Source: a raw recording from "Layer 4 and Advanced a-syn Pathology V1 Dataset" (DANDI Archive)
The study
The authors injected alpha-synuclein preformed fibrils, which seed Lewy-like aggregates, into mouse primary visual cortex (V1) and imaged neuronal calcium in vivo, in layer 4 (Scnn1a-Cre:GCaMP8s mice, 3-6 months after injection) and at an advanced stage of pathology (Thy1-jRGECO1a mice, 11-13 months).

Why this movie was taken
It is one of many recordings made to follow V1 activity; nobody chose it for what it shows. It is a spontaneous activity run in live Thy1-jRGECO1a mouse 1167, 11 months after injection; the file does not say whether this mouse got fibrils or was a control. Two-photon imaging of jRGECO1a, a red calcium indicator in excitatory neurons that brightens when they fire and does not label aggregates. Left: fluorescence, fixed contrast. Right: same field, dF/F above each pixel's 30th percentile in this clip, 0% black to +48% white; fine speckle is noise, embossed edges are tissue motion. 150 frames, 0.4 s apart (0-59.6 s), from raw frames 1889-2488 of 3000 at 10 Hz. Four raw frames are averaged per frame, with smoothing over neighbouring frames and in space, so fast events are blurred; frames are rigidly aligned (shifts up to 3 px). No bleaching correction is stated. Scale not recorded; the picture may be rotated or mirrored.

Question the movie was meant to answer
What spontaneous calcium activity, if any, occurs in this field, where and when?

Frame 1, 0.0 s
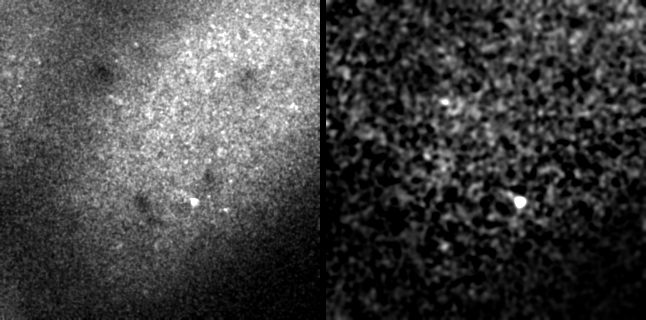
This is the visual cortex of a live mouse, where excitatory neurons carry jRGECO1a in their cell bodies and in the dense mesh of dendrites and axons between them. When such a neuron spikes, calcium enters through voltage-gated channels, binds the sensor and brightens it; pumps and buffers then clear it. In V1 of Thy1-jRGECO1a mice the signal halves within about 0.1-0.2 s once firing stops (PMC6181368). With no stimulus, activity here comes from recurrent cortical input, thalamic drive and behavioural state. The run asks which elements fire spontaneously and whether they do so together. Aggregates are unlabelled and the treatment is unknown, so pathology cannot be read from this field.

The clip opens while the neuropil is already active: the bright tissue sits about 10% above its low level in this clip, a diffuse gain that suits input shared by many fine processes. On top of it one compact element beside a vessel saturates the dF/F scale, with a short tail on one side. It may be a small cell body or a thick dendrite cut across. A weaker spot near another vessel is also clearly raised. A smaller punctum near the main one has little dF/F, suggesting steady fluorescence, possibly accumulated sensor. The dark patches are probably blood vessels.

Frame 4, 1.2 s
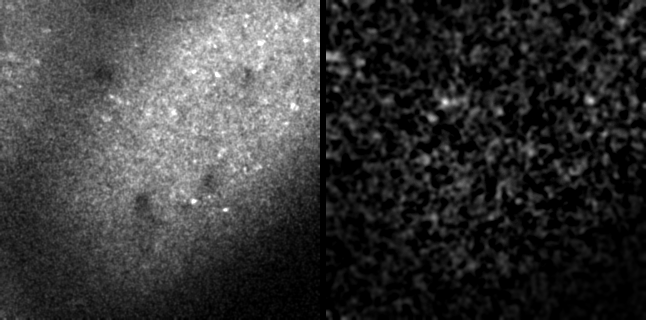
The V1 network is settling out of the active state in which the clip opened. Neuropil dF/F falls from about 10% at 0.4 s to about 3% at 1.2 s across the whole tissue, and the strongest element ends its calcium transient in step: it still saturates dF/F at 0.4 s, remains well raised at 0.8 s and is only weakly raised by 1.2 s. That fits firing having stopped, with pumps and buffers clearing calcium and the sensor releasing it. A bright point remains there in raw fluorescence, so this element also has a high resting signal.

The weaker distant spot stays strongly raised through 1.2 s, so it is a second active element. A few other compact elements brighten around 0.8 s, among them one near the dim tissue margin, and another becomes clearer at 1.2 s. Their staggered timing shows separate units firing at different moments, while the shared fall of the neuropil suggests a common input drawing to a close. The first frame is grainier because it is averaged less, so the sharper look afterwards need not mean a change of focus.

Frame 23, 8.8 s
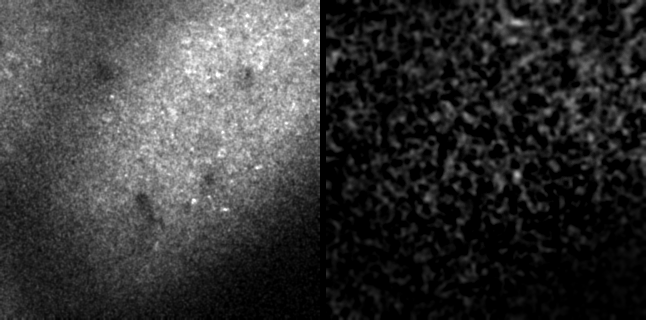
V1 activity becomes sparse: compact elements brighten briefly at different moments while the neuropil mostly lies near its low level. The weaker opening spot fades slowly and is still faintly raised at 2.8 s. At 3.6 s three separated elements rise; the one near the tissue margin was also raised at 0.8 s and so has probably fired twice. They are gone by 4.8 s. The strongest transient of this interval comes at 4.8-5.6 s, when an element in the bright tissue reaches about 42% dF/F and also brightens in raw fluorescence, with no neuropil gain around it, as expected from one unit firing alone. A different set, with a neuropil gain of about 6%, appears near 6.4 s and fades by 7.6 s.

Parts of one dark vessel profile change between a round patch and an oblique tube, so axial tissue motion may carry some structures through the plane. The neuropil starts to rise again at 8.8 s, most clearly in the brightest tissue. The outer of the two bright vessel-side puncta persists with little dF/F, fitting high resting fluorescence rather than firing; the inner one is weakly raised near 3.2 s.

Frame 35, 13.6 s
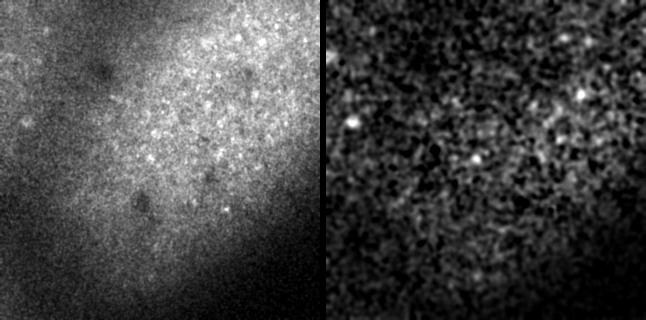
V1 passes through a second broad active episode at 9.2-10.8 s. Neuropil dF/F rises to about 9% while up to nine compact elements brighten in the same period, including one beside the small vessel that saturates dF/F at 9.2-10.0 s and others in the bright tissue, at the margin and at the field edges. The landmarks are stable and the inner vessel-side punctum is bright, so lost focus is a poor explanation and input shared across the network a good one. The inner punctum then gives its own transient, near 41% at 10.8 s. Just above the small vessel a bright ring with a dim centre stands out in raw fluorescence. jRGECO1a is kept out of the nucleus (PMC4846379), so this is probably a small cell body.

The neuropil is quiet again by 11.2 s, yet one element fires on. It holds about 45% dF/F from 10.8 to 12.4 s and is still raised at 12.8 s. This is the site that fired near 5.2 s. Two seconds at plateau is much longer than the sensor's decay, so it suggests sustained spiking rather than one short burst.

At 13.6 s several separated elements are bright over a fresh, broad neuropil rise. The inner vessel-side punctum has nearly vanished, so the plane of focus has also moved.

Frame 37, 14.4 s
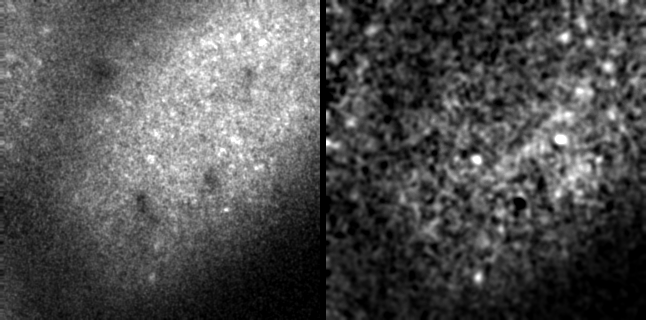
V1 enters the strongest field-wide rise so far. Between 13.2 and 14.4 s neuropil dF/F climbs from about 5% to 16%, in the bright tissue, the dimmer tissue around it and the far side of the field alike. Such a general gain fits many dendrites and axons driven together by shared input. More than a dozen compact elements stand out above it. One climbs to saturate dF/F by 14.0-14.4 s and also brightens in raw fluorescence, as expected if repeated spikes add calcium faster than pumps clear it. A neighbour already active at 13.6 s stays high, and a third, in dimmer tissue, strengthens, while one at the far side of the field weakens. Many have the compact, rounded shape expected of small cell bodies.

The plane of focus also moves: the inner vessel-side punctum is now a dark hole in dF/F, a loss of focus rather than a fall in calcium. Such a shift can bring new structures into view, so some individual elements may owe their brightness to it. It explains a gain spread over the entire tissue less easily. Movement of the animal could produce both, since running is known to shift the V1 imaging plane and to raise visual responses there (PMC7318612).

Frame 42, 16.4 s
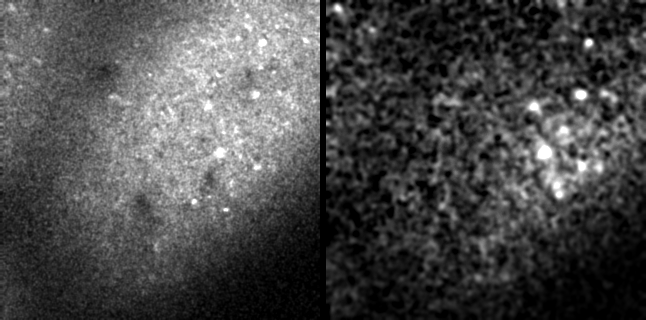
The field-wide rise in V1 continues, and a local group of cells becomes its strongest part. Neuropil dF/F holds at about 14-15% from 14.8 to 16.0 s. Over the same time the inner vessel-side punctum recovers to near its usual brightness, by 15.6 s. A gain that outlasts the return of focus is more likely shared calcium activity than motion, although tilted movement cannot be excluded.

Two compact elements farther from the group fade by about 16.0 s, while those near the dim edge of the tissue brighten in sequence: some are high by 15.2 s, others rise at 15.6 s, and the largest reaches saturation at 16.0-16.4 s. The largest stands where the ring-like profile was seen above the small vessel, and others have similar rounded outlines, so they are probably neighbouring cell bodies driven by common input. A short streak and a close pair below the largest may be stretches of dendrite.

The compact element that saturated at 14.4 s is still near 40% dF/F at 15.2-16.0 s, so it did not vanish when focus returned, which makes a real calcium rise more likely there too.

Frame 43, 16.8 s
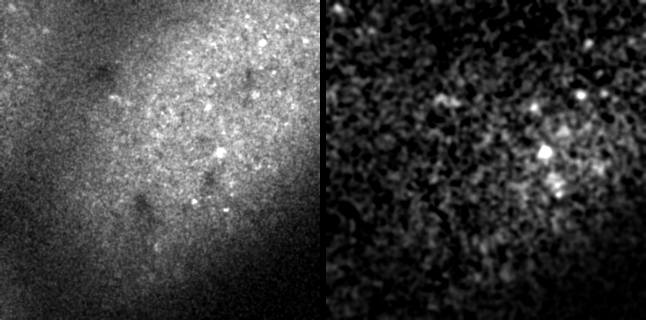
The active episode in V1 is now winding down, as input wanes and calcium is cleared. Neuropil dF/F halves in one step, from about 12% at 16.4 s to 7% at 16.8 s, and most of the local group dims with it. The largest element still saturates dF/F, so any early decline there would be hidden. Its neighbours are dimmer than at 16.4 s, one of the two elements nearest the dim tissue edge has almost vanished, and the pair below the largest has weakened but persists. The vessel-side puncta and the adjacent vessel look unchanged in raw fluorescence, so a focus shift is a poor explanation for this fall, which strengthens the case for real calcium transients.

The unequal fading could mean that separate cells stopped firing at different moments. Processes of one cell could also differ, because thin ones generally clear calcium faster than a cell body. A short, process-like streak well away from the group lies at the site of the weaker spot that was active at the start of the clip, so it is probably active again.

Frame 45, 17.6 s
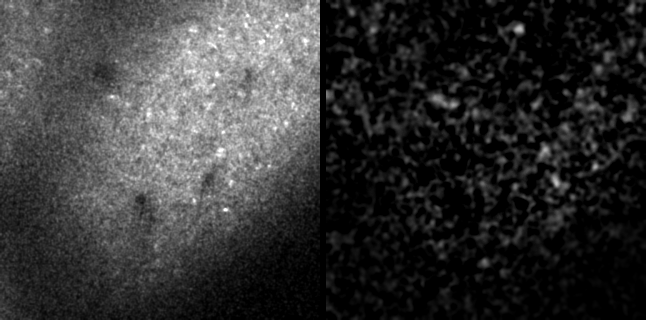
The active episode in V1 has ended: neuropil dF/F is back to about 3% by 17.2 s and 2% by 17.6 s, and the local group shuts down with it. The largest element is still strong at 17.2 s and weakly raised, near 25%, at 17.6 s; the compact elements farther from it fade over the same 0.8 s, and the pair below it leaves one faint remnant. Cells and neuropil falling together suggest that a common input ended, after which pumps and buffers cleared the calcium. One vessel-side punctum dims and the adjacent vessel becomes an oblique tube by 17.6 s, so loss of focus may exaggerate the last part of the fall. The largest element remains visible in raw fluorescence, suggesting some resting signal.

The distant streak persists while the group fades. It may be an independently active process, though it lies beside a vessel and motion could contribute. A new punctum, far from the group, rises at 17.6 s; with focus shifting, firing is uncertain.

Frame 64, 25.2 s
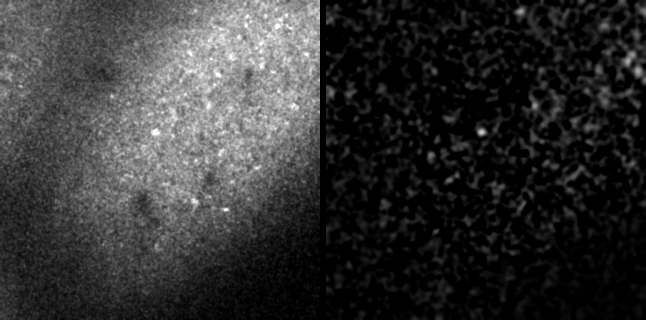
One cell of the V1 group fires again, the network brightens briefly, and then it falls to its quietest stretch so far. The ring-like profile above the small vessel, which was the largest element of the group, rises a second time to about 38% dF/F at 18.4 s and is back to baseline by 20.0-20.4 s. Its ring shape, with a dim centre where the sensor is kept out of the nucleus, and its size make a small cell body the likeliest reading. The distant streak is much weaker by 18.8 s.

At 18.8-20.0 s, mottled dF/F of up to 8% spreads through the brightest tissue. Both vessel-side puncta are visible then, so lost focus explains this poorly. Weak shared input to many dendrites and axons is plausible. The neuropil is much darker by 21.6 s and lowest near 22.8 s.

Sparse firing follows. An element at the far corner of the bright tissue saturates dF/F at 20.0 s; another, which belonged to the earlier group, fires alone near 22.0 s; and one deeper in the field rises at 25.2 s. All brighten in raw fluorescence too, fitting separate spike bursts. The inner vessel-side punctum is moderately raised at 22.0-22.8 s.

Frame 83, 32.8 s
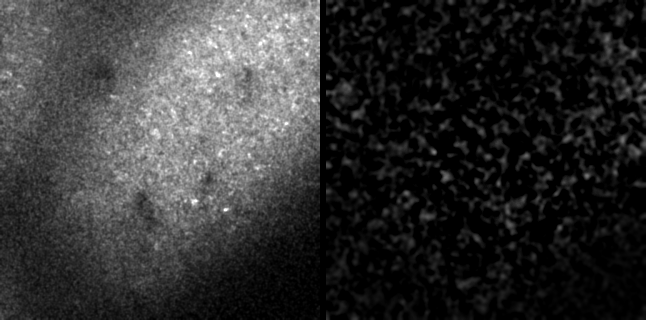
V1 stays in its sparse mode: single elements fire briefly and separately, then the field returns to near noise level at 26.4 s and again at 32.8 s. The compact element active at 25.2 s is near baseline at 26.4 s and raised again, a little less strongly, from 27.2 to 29.2 s. Repeated rises at one place fit separate spike bursts with calcium cleared between them. Another element, at the far edge of the bright tissue, gives a strong transient at 27.6 s, also visible in raw fluorescence, and is gone by 28.8 s.

The strongest events come during a weak neuropil gain of about 5% at 30.0-30.8 s. The element near the dim tissue margin that was raised at 0.8 and 3.6 s fires again, above 40% dF/F at 29.6-30.0 s. A further element in the bright tissue saturates at 30.8-31.2 s, and the short streak at 31.6 s is its fading remnant, which suggests that part of a process is included. Two puncta in the brightest tissue also rise near 30.4 s.

The inner vessel-side punctum is moderately raised from 27.2 to 29.2 s but nearly vanishes at 30.8-31.2 s, so the plane of focus has shifted briefly and may contribute to what appears then.

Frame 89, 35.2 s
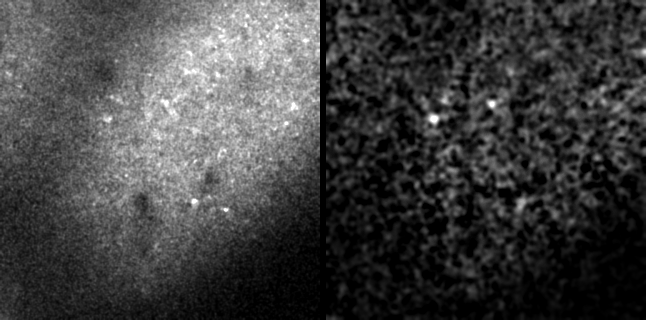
V1 stays near its noise floor until about 34.0 s, then compact elements rise one after another and the neuropil follows. The inner vessel-side punctum leads, bright in dF/F by 34.4 s and strongest, about 34%, at 34.8 s, with a weaker patch left at 35.2 s. An element in the brightest tissue is faint at 34.4 s and strong at 34.8-35.2 s, and the element near the dim tissue margin, active several times before, grows from a faint patch at 34.8 s to saturation at 35.2 s. The last two also brighten in raw fluorescence, fitting calcium added by separate spike bursts.

A mottled neuropil gain spreads over the whole tissue, from about 4% at 34.8 s to 9% at 35.2 s. The vessel-side puncta stay bright and the fine structure of the field keeps its usual pattern, so this rise is better explained by shared input to many processes than by a change of focus, though small movements cannot be ruled out. The staggered onset of the compact elements shows that individual units joined at different moments.

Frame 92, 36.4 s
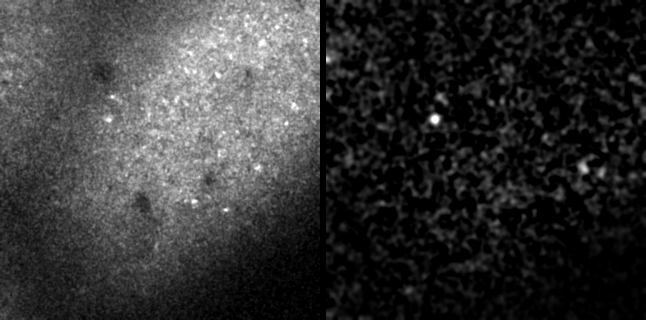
The V1 element near the dim tissue margin stays active while the neuropil gain around it collapses. Its dF/F saturates from 35.2 to 36.4 s, so calcium is probably being topped up by continued spiking, although saturation hides its exact course. A close neighbour, at the site of the weaker spot seen at the start of the clip, peaks near 35.6 s and is fading by 36.4 s; it could be a process of the same neuron or a separate unit sharing its input.

The neuropil gain peaks at about 10% near 35.6 s, is nearer 6% at 36.0 s and is mostly gone by 36.4 s. The field's fine structure keeps its usual pattern throughout, so the end of shared input is the likelier cause. The margin element outlasting it shows that single-cell firing and the network-wide rise can separate.

The element in the brightest tissue fades by 36.0 s in both raw fluorescence and dF/F, as an active unit would. A new pair across the bright tissue, clear at 36.4 s, lies where members of the 16 s group were active.

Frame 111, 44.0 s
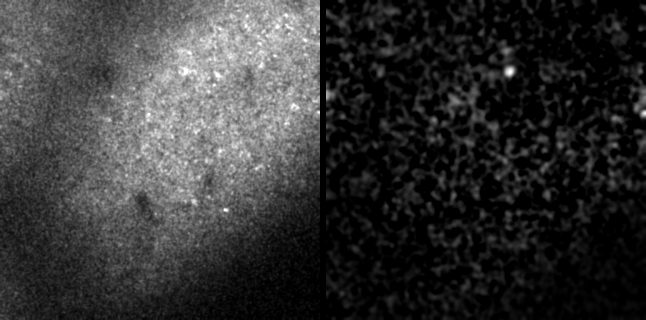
The V1 margin element fires in at least three bouts before the field goes quiet. After saturating until 36.4 s it drops to about 26% dF/F at 37.6 s, saturates again at 38.4-38.8 s, falls to about 33% at 40.0 s, rises once more to 42% at 40.8 s and is near baseline by 41.6 s, with raw fluorescence following. Dips that stop short of baseline fit continued or repeated spiking with partial clearance between bouts.

At 38.4-38.8 s a second compact element brightens farther into the tissue, and the one at the far corner that fired at 20.0 s saturates again. Neuropil dF/F rises by about 7% between there and the middle of the bright tissue, less elsewhere. Both vessel-side puncta remain visible, so shared local input is plausible. By 42.8 s that same corner is unusually dark, about 6% below its usual low level. A lull in local input could do this, as could a delayed blood-volume increase absorbing light, or motion.

The inner vessel-side punctum dims from 42.4 s, so focus is shifting. At 43.6-44.0 s another element strongly raises dF/F and brightens in raw fluorescence as a small ring, probably a cell body firing. A spot at the field edge also rises, but motion could bring it into view.

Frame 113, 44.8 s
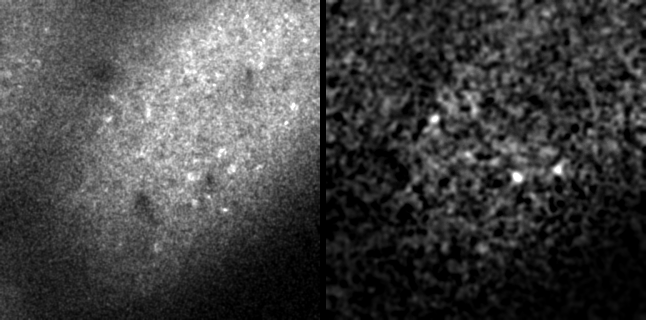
V1 passes into another broad rise: neuropil dF/F climbs to about 6% at 44.4 s and 10% at 44.8 s across the whole tissue, and three compact elements brighten with it. The element bright at 44.0 s is weaker at 44.4 s and gone by 44.8 s, fitting calcium clearance after a short burst, though its raw profile fades along with fine puncta around it, so focus may speed that fall.

Of the three, the margin element and one beside the small vessel rise almost together, near 37% at 44.4 s and saturating by 44.8 s, while a third, across that vessel, follows by 44.8 s. The first two have fired before, the margin element repeatedly and the one beside the vessel during the 9.2-10.0 s episode, so they are known active units rather than newcomers to the plane. All three brighten in raw fluorescence, and their rounded outlines suit small cell bodies.

The inner vessel-side punctum has been dim since 42.4 s, two seconds before these rises began. Focus is therefore off its usual depth, but the onset of the brightening does not match the onset of the shift, which leaves shared input as the better explanation without excluding motion.

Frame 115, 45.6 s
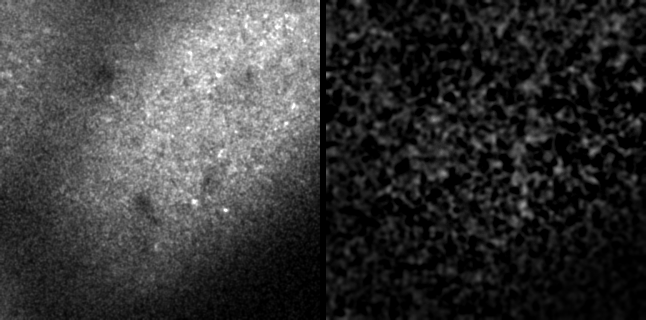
The V1 field drops back toward its noise level as the shared rise ends. Neuropil dF/F is already lower at 45.2 s, while the three compact elements are still strong, and falls to about 3% by 45.6 s. The three then decline together, from about 40-45% dF/F at 45.2 s to 16-21% at 45.6 s. A fall of that speed is within the sensor's reach, since its signal halves within a few hundred milliseconds once spiking stops, so waning common input followed by calcium clearance can account for it.

Focus is also changing: the inner vessel-side punctum and many fine puncta return as the raw profiles of the three weaken, so tissue has moved back toward its usual depth and may sharpen the shared exit. Shared input and movement remain entangled here, but the fact that neuropil faded before the cells, and that two of the cells had fired earlier, favours a real calcium event.

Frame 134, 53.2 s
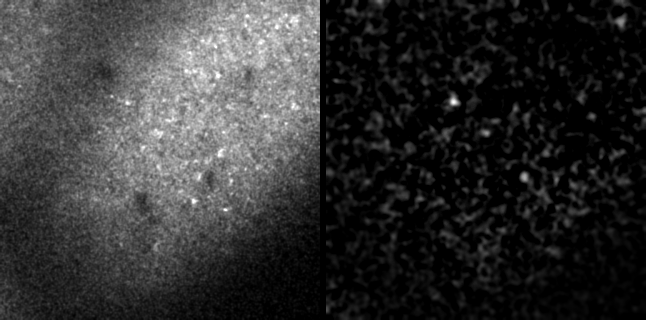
V1 returns to near-silence, broken by a few single elements. The remaining neuropil dF/F is back to baseline by 46.8 s. The inner vessel-side punctum fires as it goes, reaching about 34% dF/F at 46.4 s and returning to baseline by 48.0 s. Focus had recovered slightly earlier, which may add to its rise, but returning to its usual depth would not lift it this far above baseline.

A small element beside the vessel rises from 50.0 s, peaks near 34% at 50.4 s, is gone by 52.0 s and returns in the same place at 53.2 s, which fits two spike bursts in one unit or process. A neuropil gain near 52.0 s is under 2%, too weak to interpret, and has subsided by 52.8 s.

At 53.2 s a compact element near the tissue margin, distinct from the one that fired repeatedly at 35-41 s, is brightest at about 39% dF/F, with weaker ones in the bright tissue and at its far corner. It also brightens in raw fluorescence, as firing predicts. The inner vessel-side punctum keeps its usual brightness, so a change of focus is not needed to explain this onset.

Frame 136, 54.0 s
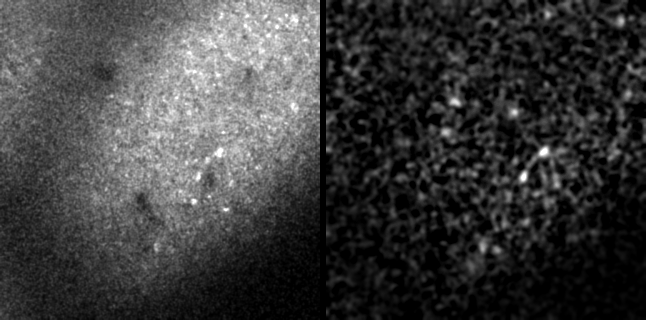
A cell body and a process in V1 probably light up together. The small element beside the vessel, already raised at 53.2 s, strengthens at 53.6 s and nearly saturates dF/F by 54.0 s. A neighbour joins it at 53.6 s and also nearly saturates by 54.0 s, when a thin curved bridge links them. That neighbour is the ring-like profile above the vessel, the largest element of the group near 16 s, so it is probably a soma, with the bridge one of its dendrites and the smaller element a swelling on it or a second unit lying along it. Both brighten in raw fluorescence, fitting spike-driven calcium. Spikes would travel between them far faster than 0.4 s, so the later rise of the soma is not conduction. The small element also fired without the soma near 50.4 s, which could mean local dendritic calcium entry or a separate neuron.

The margin-side element from 53.2 s is fading slowly by 54.0 s while other compact spots appear and neuropil dF/F rises to about 5%. The vessel-side puncta keep their usual brightness, so shared input is more likely than focal motion, though small movement could still help the bridge become visible.

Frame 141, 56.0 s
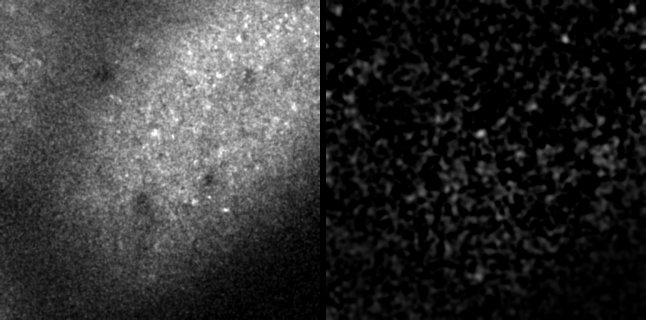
The active V1 cell now shows branches, and its transient ends within about two seconds. At 54.4 s streaks fan out from the ring-like soma above the vessel, which still saturates dF/F; they are probably its dendrites. One runs to where a member of the pair below it lit up near 16.4 s, so that pair probably included a dendrite of this same cell. The smaller swelling dims by 54.4 s as that streak strengthens. The soma stays near 40% dF/F at 54.8 s, is weak by 55.2 s and close to background by 55.6-56.0 s, fitting the end of firing and calcium clearance; thinner processes clearing sooner would explain the order.

Neuropil dF/F peaks at about 10% across the tissue at 54.4 s, is still near 9% at 54.8 s and already lower at 55.2 s. The inner vessel-side punctum keeps its usual brightness at the peak and dims only from 55.2 s, so waning shared input is the likelier cause of the fall, with motion deepening the later lull.

At 56.0 s a compact element brightens in both signals against quiet neuropil. It is the one that fired at 25.2 and 27-29 s, so a fresh spike burst is likely.

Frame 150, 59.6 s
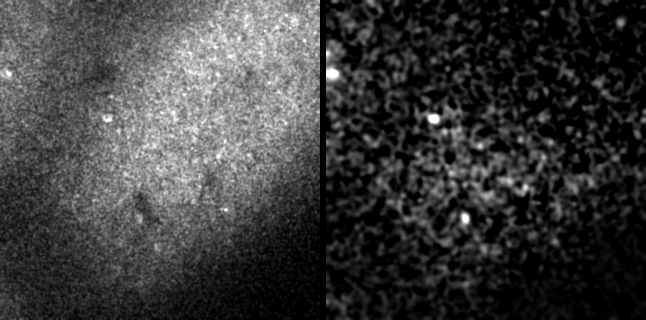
Sparse firing ends this V1 recording, after a broad, weak neuropil rise. The compact element from 56.0 s fades by 57.2 s. The element at the far corner of the bright tissue, which fired at 20.0 and 38.8 s, fires strongly again, at 40-45% dF/F from 56.4 to 57.2 s, and is gone by 58.4 s. Neuropil dF/F spreads through the bright tissue to about 6% at 57.6 s and collapses by 58.4 s. The vessels and the outer vessel-side punctum change little meanwhile, so waning shared input is a plausible cause, although the inner punctum is dim through this stretch.

The recurrent margin element, moderately raised at 56.4-57.2 s, saturates dF/F at 59.2-59.6 s, suggesting renewed spiking. In raw fluorescence it becomes a small ring with a dim centre, as expected of a cell body whose nucleus lacks sensor. Elements at the field edge and beside the oblique vessel join by 59.6 s, the latter also faintly ring-shaped, but the inner vessel-side punctum remains dim and the last frame is grainier, so motion and noise leave those two less certain. Across the clip, compact transients from probable cell bodies recur at the same sites, and many coincide with field-wide neuropil rises.

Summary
In this mouse's V1, excitatory neurons report firing through jRGECO1a: spikes admit calcium, the sensor brightens, and clearance dims it within a few hundred milliseconds of the last spike. Activity combined sparse transients in compact elements with repeated field-wide neuropil rises. The clip opened in one such rise (about 10%), with the inner vessel-side punctum strongly active. A second came at 9.2-10.8 s. The strongest ran from 13.2 to 16.8 s, reached about 16% across the whole tissue, and ended with a local group of cells that peaked near 16.4 s and had almost shut down by 17.6 s. Smaller rises followed near 19.2, 30.4 and 38.6 s, then larger ones, about 10%, near 35.6, 44.8 and 54.4 s, and a weak one near 57.6 s. Between them the field was almost silent, for example at 22.8, 32.8 and 49.2 s. Single elements fired alone at 5.2, 10.8-12.8, 25.2 and 46.4 s. A margin element fired at least seven times, longest from 35.2 to 41.2 s. Several active elements are small rings or discs, probably cell bodies with unlabelled nuclei, and one showed dendrite-like branches at 54.4 s.

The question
Spontaneous activity occurs, at two scales. Compact transients recur at fixed sites, mostly in or along the margin of the bright tissue. Broad neuropil rises, each lasting about 1-4 s, lift all of the tissue and are accompanied by more active elements: on average about seven stand out when neuropil is above 5%, against one or two when it is near baseline. This suggests shared input to the local network. Most rises occur with stable landmarks; at 14.4 and 44.8 s focus was also displaced, so motion may contribute there. The best single-unit evidence is the opening transient (0-0.8 s), the element at 10.8-12.8 s, the local group (16.4 s) and the margin element (35.2-41.2 s). Averaging, a saturated scale and focus shifts prevent exact counts, spike timing or fine synchrony. Pathology cannot be judged.

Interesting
1. The inner vessel-side punctum has repeated transients (near 0, 10.8, 22.4, 28, 34.8 and 46.4 s) and a high resting signal, whereas its smaller outer neighbour stays bright with little dF/F. jRGECO1a accumulates in lysosomes, and spots rich in it have a higher baseline and smaller responses (PMC4846379; also seen in Thy1 lines, PMC6181368), which could explain the outer one; autofluorescent age pigment is an alternative. The inner may be a small soma or thick dendrite. Fairly sure of the contrast, unsure of the cause. Test with z-stacks, a lysosomal marker and a spectral or calcium-insensitive control.

2. The ring-like cell above the small vessel led the 16 s group, fired again at 18.4 s, and at 54.4 s lit up with processes reaching a member of that group. So some group members may be dendrites of one neuron, while others are probably neighbouring cells sharing input. Fairly sure of the repeated site, less sure of the branching. Test with fast volumetric imaging of sparsely labelled neurons.

3. The largest neuropil rise came with a focus shift but outlasted it: the landmarks were back by 15.6-16.0 s with neuropil still near 15%. Another recording of this mouse at the same age shows a similar event, about 24% for some 4 s, also with displaced landmarks. In V1, neuropil fluctuations are coherent over at least 200 micrometres and depend on brain state (PMC5519560), and running both shifts the plane and raises visual responses (PMC7318612), so bouts of movement or arousal may drive both. Sure of the association, unsure of the cause. Test with running and pupil recordings, axial tracking and a static reference fluorophore.

